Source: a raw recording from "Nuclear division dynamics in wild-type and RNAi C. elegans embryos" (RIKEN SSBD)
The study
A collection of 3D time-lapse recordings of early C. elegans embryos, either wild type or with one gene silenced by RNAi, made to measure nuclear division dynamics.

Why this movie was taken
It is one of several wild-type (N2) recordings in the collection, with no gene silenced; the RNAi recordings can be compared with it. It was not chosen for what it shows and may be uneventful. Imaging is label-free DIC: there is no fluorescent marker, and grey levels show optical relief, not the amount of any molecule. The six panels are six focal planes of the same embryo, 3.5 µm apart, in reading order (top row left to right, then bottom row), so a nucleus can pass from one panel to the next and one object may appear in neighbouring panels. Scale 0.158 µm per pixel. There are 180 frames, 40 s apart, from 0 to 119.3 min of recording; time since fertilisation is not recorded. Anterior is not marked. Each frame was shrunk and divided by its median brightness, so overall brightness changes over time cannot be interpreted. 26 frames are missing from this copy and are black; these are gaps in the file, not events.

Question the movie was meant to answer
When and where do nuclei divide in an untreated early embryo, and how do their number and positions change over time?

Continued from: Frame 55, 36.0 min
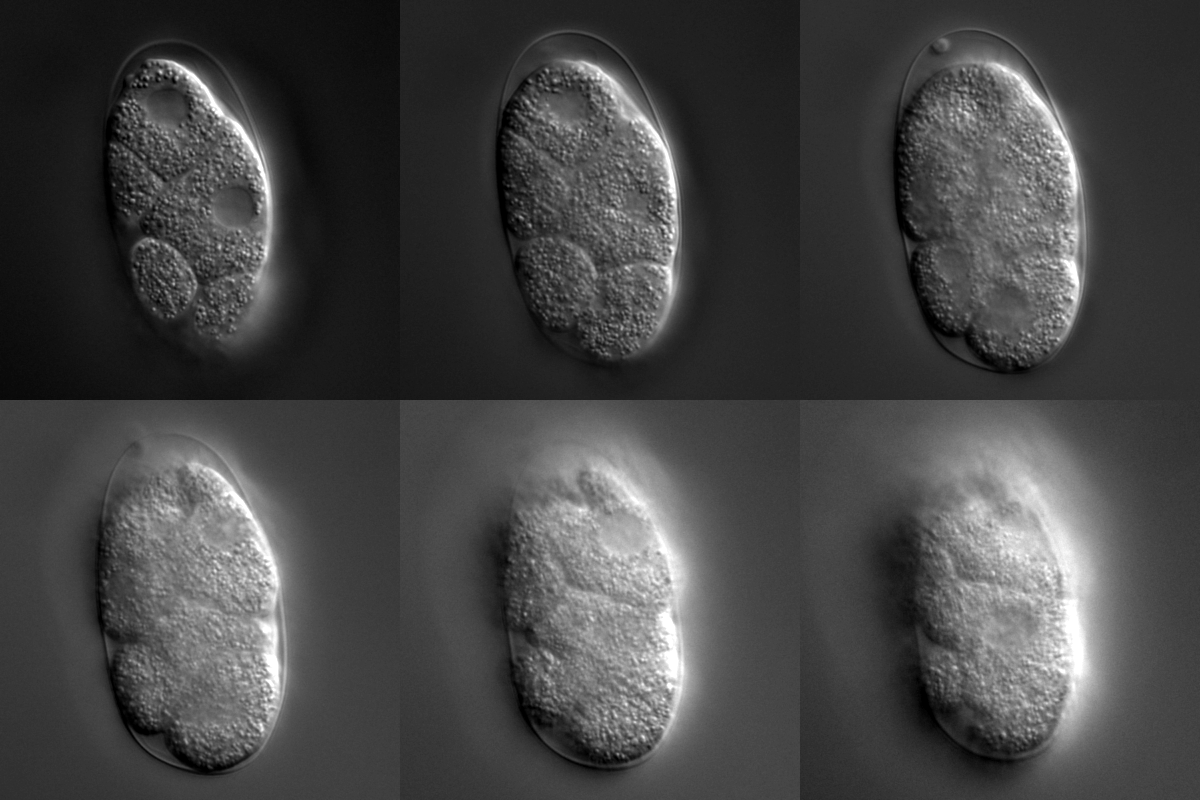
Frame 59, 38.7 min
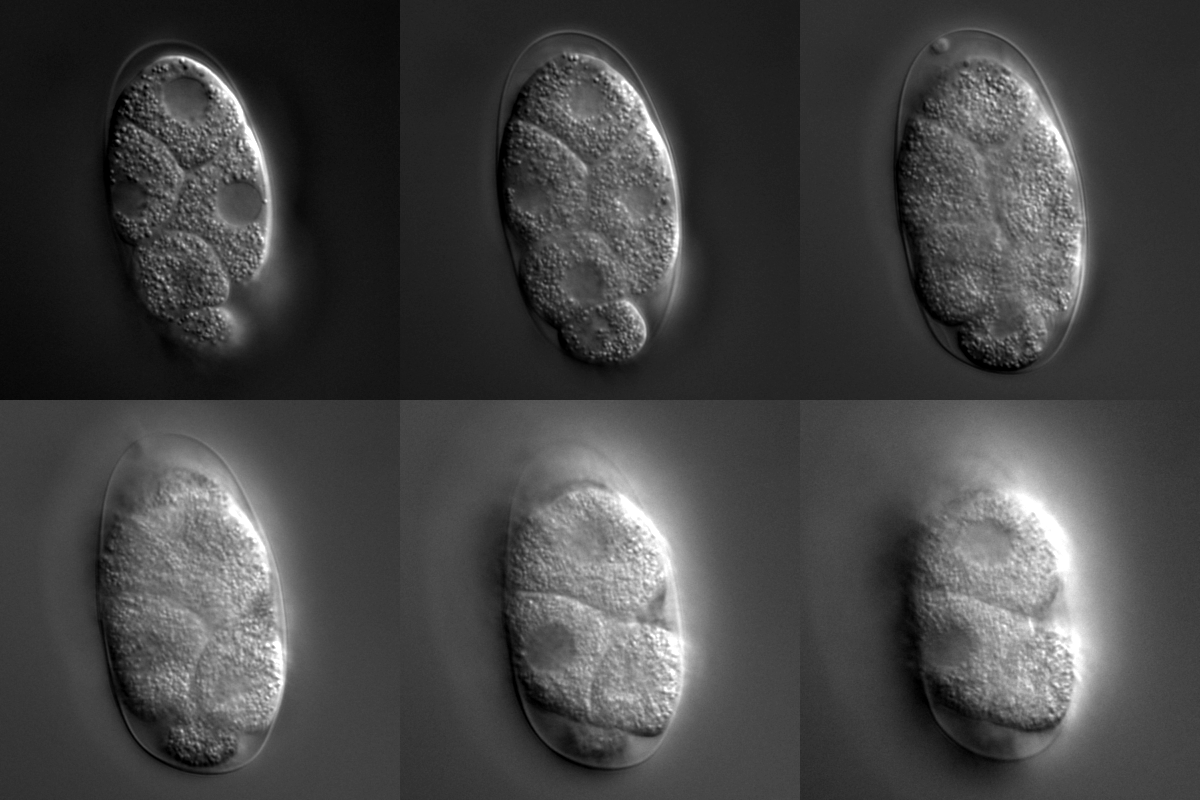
P2 has divided unequally into C and P3, completing the eight-cell embryo just under 3 min after EMS cleaved. P2's clear zone was already broad and transverse by 36.7 min and stretched further by 37.3, as expected of a spindle elongating across the cell, so the blurred clear area at 36.0 min was probably prometaphase or later. By 38.0 min the small P3 was pinched off at the posterior pole. It now lies in the shallow and middle planes against E, while the larger C sits dorsally and deeper, beside ABpr. In other embryos P2's polarity is reversed, placing the germline daughter next to E, which this arrangement fits.

E has moved inward as its clefts with MS and ABpl closed, probably as adhesion spread after mitosis. MS and E now show clear rebuilt nuclei. The four AB nuclei remain intact, and ABpr's has moved ventrally, probably as C displaces its neighbour.

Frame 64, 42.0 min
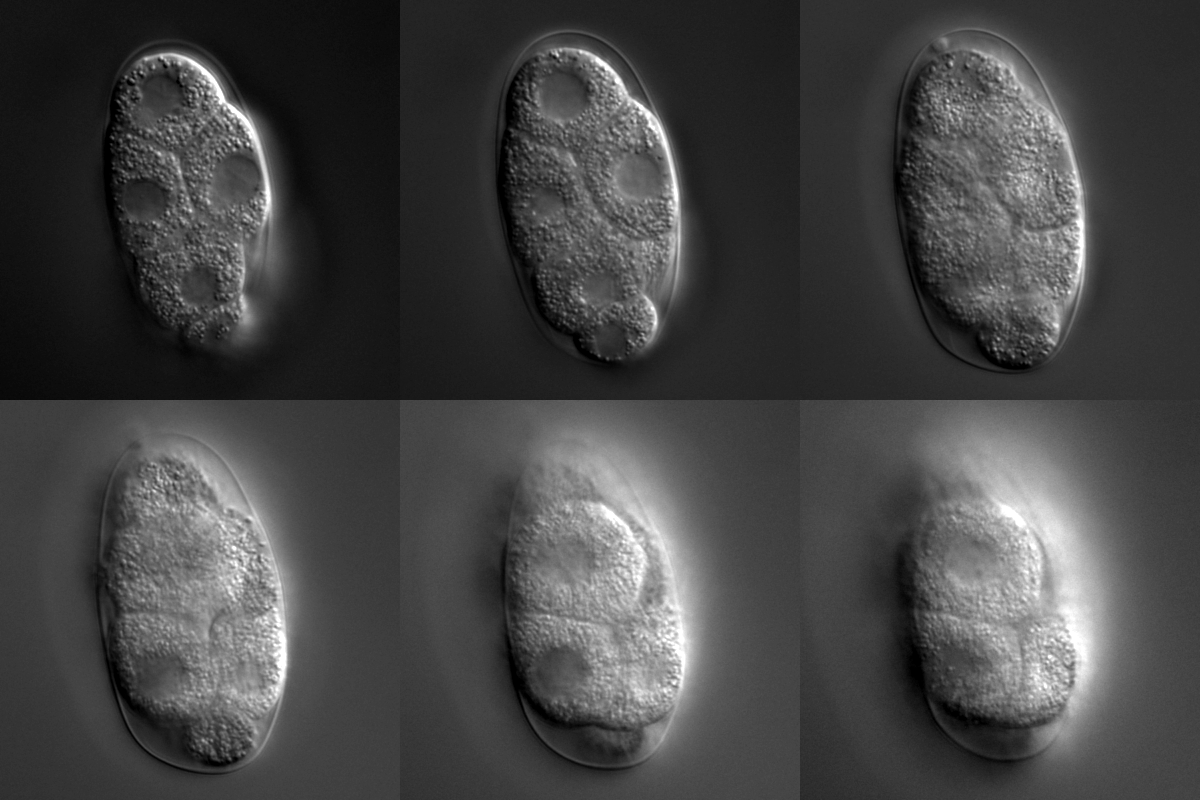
The embryo is still at eight cells and in interphase, but its cells are repacking. MS, E and the four AB granddaughters all keep smooth nuclei with no furrow, and P3's small clear area has become a distinct disc since about 40 min, so its nucleus has re-formed after P2's division.

ABpl has moved the most. Its posterior end has drawn back from beside E, and its enlarged nucleus has shifted anteriorly, leaving a smooth curved boundary with its ventral neighbours. ABal has pushed further into the anterior space, while ABar has become rounder and left the dorsal shell wall, opening a cleft there. Rising cortical tension in the AB cells before their next mitosis could explain the rounding, but ABpl may also be crawling: in other work it migrates by actin-based protrusions during chiral rearrangement. No protrusion is resolved here.

MS's nucleus has moved inward and E's toward P3, probably by microtubule centring. The MS–E outline has faded as those cells flattened together, consistent with post-mitotic relaxation.

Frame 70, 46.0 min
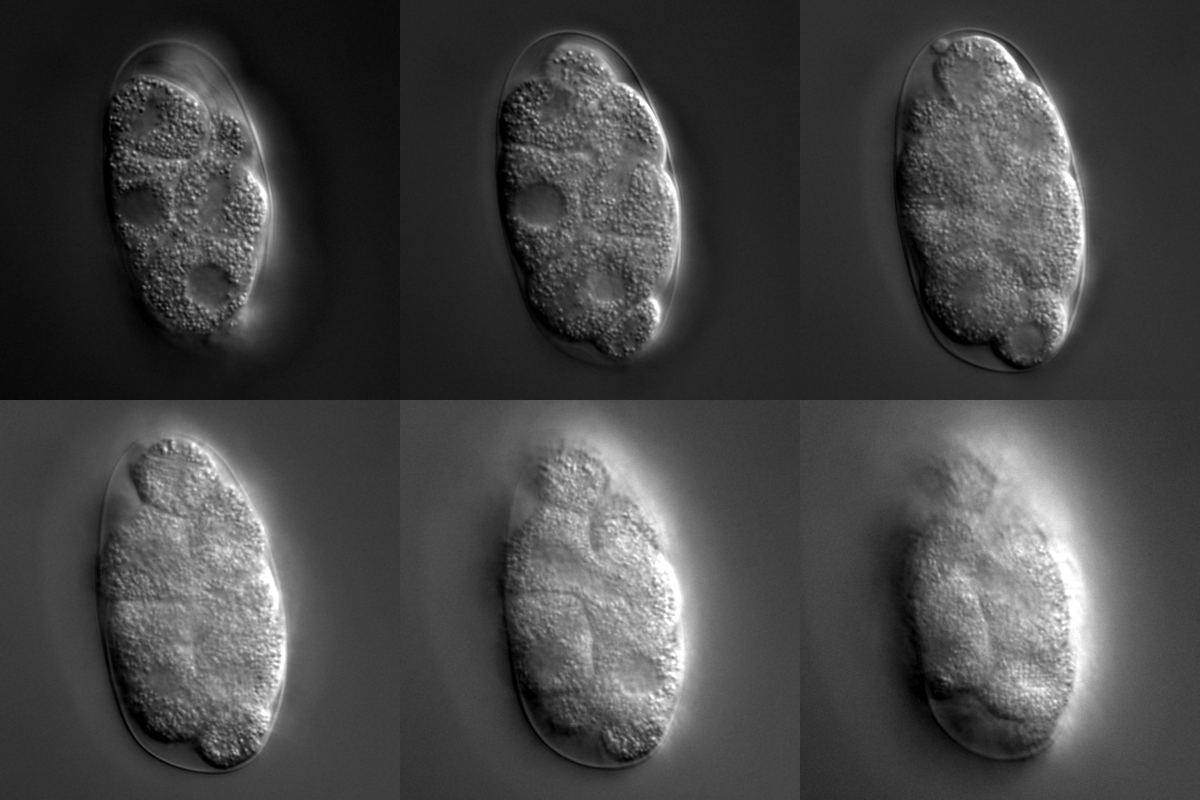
The four AB granddaughters have entered mitosis nearly together and are in or just past cytokinesis, taking the embryo toward twelve cells. Their nuclei shrank and faded from about 43 min and were largely gone by 44.0, about 14 min after ABa and ABp lost theirs, so the AB cycle has kept its pace. ABar's earlier rounding now looks mainly premitotic.

ABal's division is clearest. By 45.3 min one probable daughter bulged at the anterior pole in the middle and deep planes, while the other stayed shallow and posterior to it. This implies a spindle oblique to both the long and left–right axes. New dorsal notches and boundaries suggest that ABpl has also cleaved. ABar and ABpr have lost their rounded outlines, but their daughters are not cleanly resolved at depth.

MS and E retain intact nuclei, so they trail the AB lineage. P3 also keeps its nucleus, now deeper and better separated from E, probably because the dividing AB cells are repacking their neighbours.

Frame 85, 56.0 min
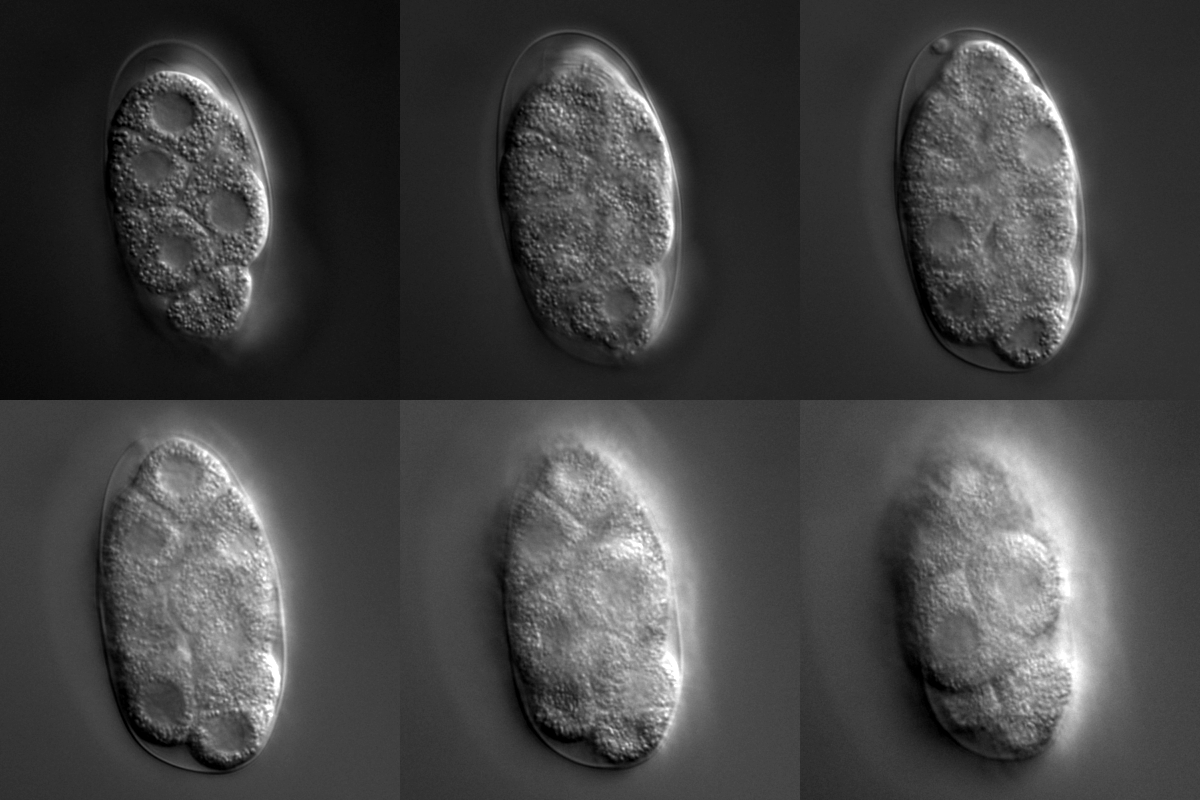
The non-AB lineages have caught up: MS, then E, and probably C have divided, while the AB daughters have returned to interphase. Those AB nuclei were re-forming from about 47 min and are now round discs at several depths, confirming that the AB round finished. MS kept a clear nucleus through 48.7 min; its outline had blurred by 50.0, and the cell had cleaved by 52.0. E's nucleus stayed distinct through 50.0. By 52.0 an elongated clear zone had replaced it, a furrow was cutting across E at 52.7, and by 54.0 an anterior and a posterior daughter lay apart on the shallow side.

The ventral cleft seen at 52.7 min closed within two minutes, probably as post-mitotic tension fell and adhesion spread.

C's large nucleus was clear at 52.7–54.0 min, faded at 54.7 and was gone by 55.3, and a dorsal notch with a deep boundary now cuts into its former territory, so C is probably dividing along the long axis. P3 still has an intact nucleus, fitting the germline's slower cycle. The embryo therefore has about 14 cells, becoming 15 as C cleaves; overlapping AB cells make their individual identities uncertain.

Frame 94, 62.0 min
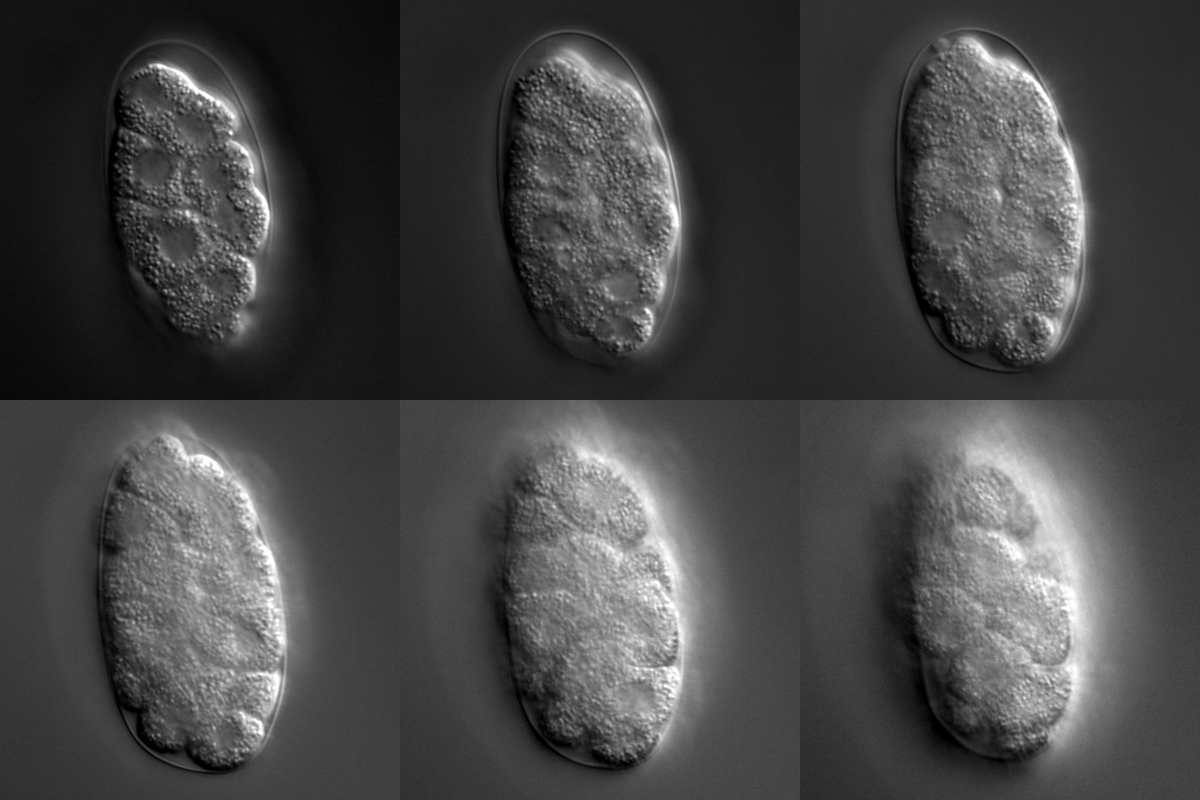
The eight AB-derived cells are going through their next mitosis, taking the embryo toward roughly 23 cells. Most of their nuclei were still clear at 58.7 min. By 61.3–62.0 min several superficial and deep ones had gone, and the outer surface became scalloped as cells rounded and probably furrowed. One deep cell shows the sequence best: it rounded up around its nucleus by 58 min, elongated without a nucleus by 61.3, and by 62.0 boundaries had replaced it with what are probably two daughters. AB nuclei were last lost near 44 min, so this cycle took about 16–17 min, slightly longer than before.

C has completed its division: a new boundary crosses its former territory from 56.7 min, and a nucleus became distinct in the posterior of its two probable daughters by about 59 min, though rounding of the deep AB cell also deepened the notch there.

Several nuclei persist through the AB mitoses, including those of the MS and E daughters, fitting their slower clocks. P3, rounded at the posterior pole, kept a clear nucleus to 61.3 min, but only a small, irregular clear area remains at 62.0, so its envelope is probably breaking down.

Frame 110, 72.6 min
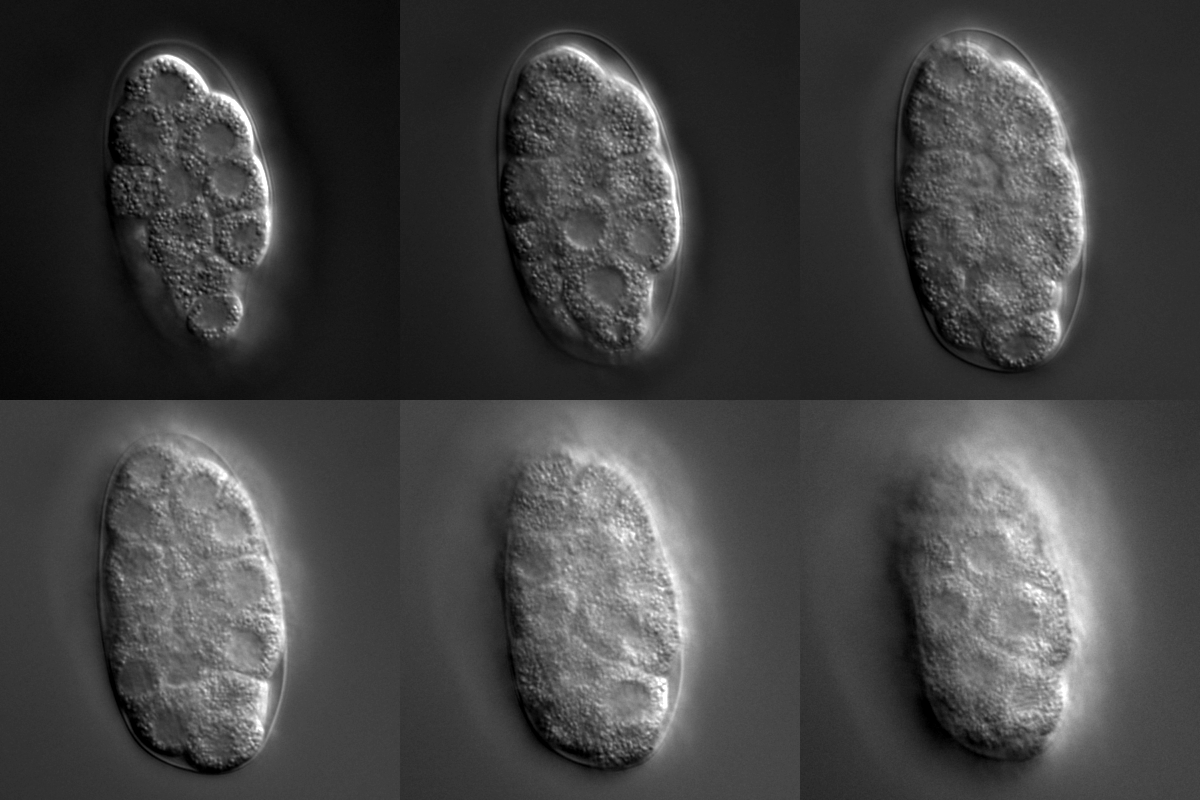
The AB-derived cells are back in interphase, with about 16 expected, while both MS daughters have just divided. Nuclei were visible again in several AB-derived cells by 65.3 min. By 67–70.6 min they had enlarged into round discs with sharp boundaries between neighbours, probably through nuclear import while DNA replicates. No synchronous nuclear loss has followed, so the next AB round has not begun.

The two large MS-daughter nuclei on the ventral side swelled by 70.0 min and were gone by 71.3. The shallow one's cell then elongated obliquely and had separated into two by about 72, some 20 min after MS cleaved; the deeper one bulged and probably split at the same time.

The two large posterior nuclei that kept their envelopes through both rounds trace back to E's daughters, Ea and Ep. After 69.3 min the anterior one sank about one focal plane, and the shallow surface over it drew inward by 72.6. In other embryos Ea and Ep begin to internalise at the 26-cell stage (PMC3583717), about the count expected here, so this is probably early gastrulation, although apical constriction is not resolved.

A small posterior cell appeared in the shallowest plane by 63.3 min and soon held a clear nucleus, while another lies deeper. P3 has therefore probably divided into P4 and D along depth, although its cleavage was not resolved.

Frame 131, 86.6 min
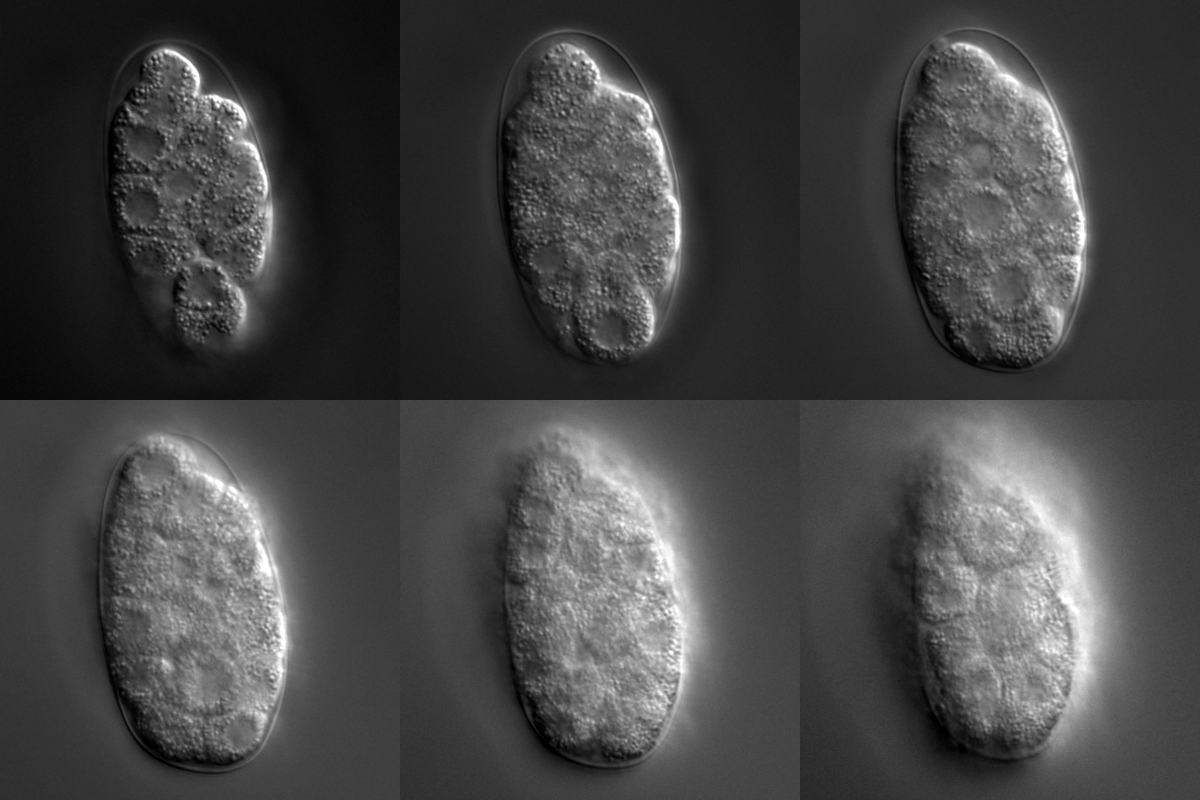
The AB-derived cells are entering their next mitosis, which should take them from about 16 toward 32. Their nuclei stayed large and clear through 84.0 min, but by 86.6 several superficial ones had gone and the outer surface was newly notched, with anterior cells bulging as knobs. Mitotic rounding and early cytokinesis are likely, though individual furrows are unresolved. AB nuclei were last lost near 61 min, so this cycle took about 24–25 min, clearly longer than before; lengthening AB cycles are normal in other embryos.

Earlier in the interval the two C daughters probably divided. Their large deep dorsal nuclei were clear to 77.3 min, faded at 78.7 and were gone by 80.0, with new boundaries by 80.7. The deep cleft beside them closed between 80 and about 84 min, probably through repacking.

Ea and Ep keep their large nuclei, which now both lie about one focal plane deeper, with cells above them. Remaining undivided more than 30 min after E cleaved fits the delayed cycle that accompanies ingression in other work (PMC4152275). P4 has meanwhile kept its nucleus and shifted about 4 µm anteriorly, toward the surface above Ep; in other embryos P4 moves over Ep by blebbing as Ep internalises (PMC3583717). This strengthens the gastrulation reading, but apical constriction itself is not resolved.

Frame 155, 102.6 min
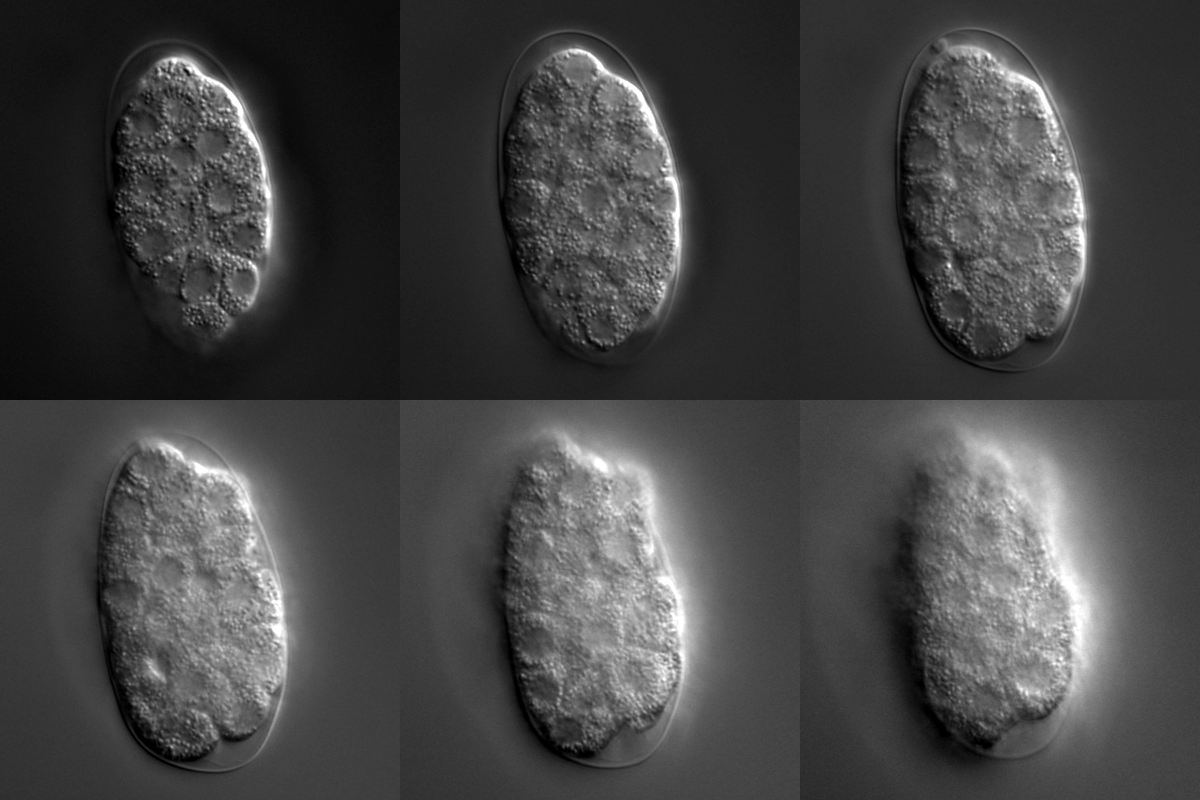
The AB-derived cells have completed the round they were entering and are back in interphase, so about 32 are expected. Some anterior cells still bulged at 89.3 min, but nuclei were reappearing by 92.0–94.6. By 97.3–102.6 min the surface had smoothed and many smaller round nuclei filled the shallow planes, as expected when cleavage without growth halves cytoplasm and nuclei scale with it. No new synchronous nuclear loss has followed.

The two large interior nuclei, Ea and Ep by their history, blurred together from about 90.7 min and were gone by 93.3. The next deeper planes did not gain equally clear discs, so division toward four gut precursors is more likely than sinking out of focus. The timing fits: this is about 39 min after E cleaved and 20 min after the MS daughters divided, and in other wild-type embryos that second lag averages 19 min (PMC4152275). The furrows are not resolved.

At the posterior end D divided. Its large nucleus stayed clear to 95.3 min, blurred by 96.0 and was gone by 97.3, leaving one daughter beside P4 and a second, granule-rich one at the pole. P4's own nucleus persists, fitting the germline's slower cycle. A shallow oblique cleft opened and closed during repacking, while a posterior notch persists.

